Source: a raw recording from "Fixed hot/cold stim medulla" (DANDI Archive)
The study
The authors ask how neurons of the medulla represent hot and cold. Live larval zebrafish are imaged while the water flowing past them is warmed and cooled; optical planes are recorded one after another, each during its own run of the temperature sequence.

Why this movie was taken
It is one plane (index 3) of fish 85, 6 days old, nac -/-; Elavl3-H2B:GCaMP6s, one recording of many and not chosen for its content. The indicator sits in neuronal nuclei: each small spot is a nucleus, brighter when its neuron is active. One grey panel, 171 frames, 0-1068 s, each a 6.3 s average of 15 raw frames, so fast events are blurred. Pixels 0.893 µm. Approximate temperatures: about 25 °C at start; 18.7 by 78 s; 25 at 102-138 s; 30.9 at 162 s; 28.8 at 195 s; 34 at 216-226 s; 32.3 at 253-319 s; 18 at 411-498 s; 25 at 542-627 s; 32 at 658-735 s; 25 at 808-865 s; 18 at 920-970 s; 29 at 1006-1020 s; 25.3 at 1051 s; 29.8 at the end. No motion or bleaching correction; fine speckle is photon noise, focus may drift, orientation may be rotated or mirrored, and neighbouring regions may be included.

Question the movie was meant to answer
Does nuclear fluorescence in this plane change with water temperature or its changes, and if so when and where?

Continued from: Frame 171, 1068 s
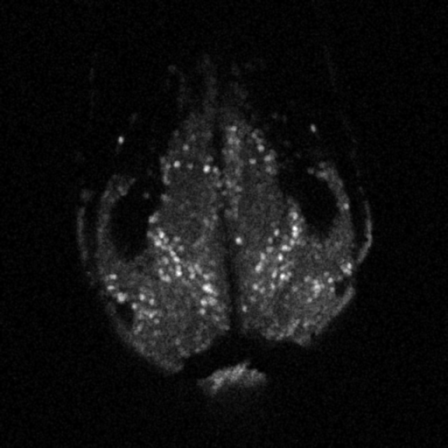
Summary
This plane probably cuts the dorsal hindbrain: two halves of packed neurons around nucleus-poor neuropil, tapering toward the caudal medulla, with a separate patch of cerebellum or midbrain across the rostral gap. When a neuron fires, calcium reaches its nucleus and H2B-GCaMP6s brightens, then fades over seconds. Most neurons stayed dim while sparse groups took turns: clusters beside the neuropils, rows toward the midline, a midline group and rostral groups.

All three coolings to 18-19 °C recruited the same groups gradually once the water fell to about 22 °C (peaks at 75, 427 and 930 s). The response fell by about a third to a half during both prolonged 18 °C holds but did not disappear. Cooling from 32 to 25 °C recruited few neurons. Heating recruited rows and lateral cells (151-220, 641-666, 1068 s), often abruptly and with displacement, and activity stayed moderately raised on the warm plateaus. Lateral rostral neurons recurred in rewarmings. Bursts also arose at a steady 25 °C (132, 584, 597 s).

Low temperature therefore probably drives much of this activity through skin sensory input to hindbrain circuits, while swimming or arousal probably adds the abrupt bursts. The brain's depth changed with temperature, so many cell-by-cell gains and losses elsewhere are changes of view.

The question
Yes for cold, and probably for heat. At matched depth, 75-102 of 247 nuclear positions are brighter in each cold than at 811-836 s (25 °C), 39 of them in all three colds, and none is dimmer. About twenty positions stay bright late in both 18 °C holds. Three other planes of this fish and one of another larva show the same three peaks, so this response is reproducible. Because it needs cold water rather than cooling and then partly adapts, it fits a low-temperature signal with a phasic part; slowed calcium clearance in cold may enlarge it.

Heat responses are weaker. At nearly matched depth, 28 of 239 positions are brighter at 32 °C than at 25 °C and 5 are dimmer, while two 25 °C periods differed by 5 and 10, so a modest warm-level signal is likely. Responses to heating itself at 214, 647 and 1068 s are less secure because of displacement. The 25 °C bursts show that temperature is not the only driver.

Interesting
1. The rostral groups of the two halves sometimes peaked in turn (57-88, 660-697 s). This could reflect competition between sides or a left-right rhythm such as that of the anterior hindbrain region that controls swimming orientation in larvae (PMC12803470), but depth changed in the first case. Low confidence. Record tail or eye movements and test the correlation between sides after motion correction.

2. The largest burst came at a steady 25 °C (597 s), and two of three other planes of this fish, recorded separately, burst at 591-597 s. An unrecorded event at this point of the sequence, or chance swimming, could explain it; another larva did not burst then. Low to moderate confidence. Compare the equipment log and tail recordings across all planes.

3. Clusters beside the neuropils and midline neurons outlasted the rows and rostral groups at a steady 18 °C (452-509 s, and again before 970 s). They could be tonic cold-coding cells beside faster-adapting ones, or cells that clear calcium slowly. Moderate confidence that the persistence recurs, low about cause. Hold the cold for longer, step the temperature at different rates, and identify the cells by marker or atlas registration with electrical recording.

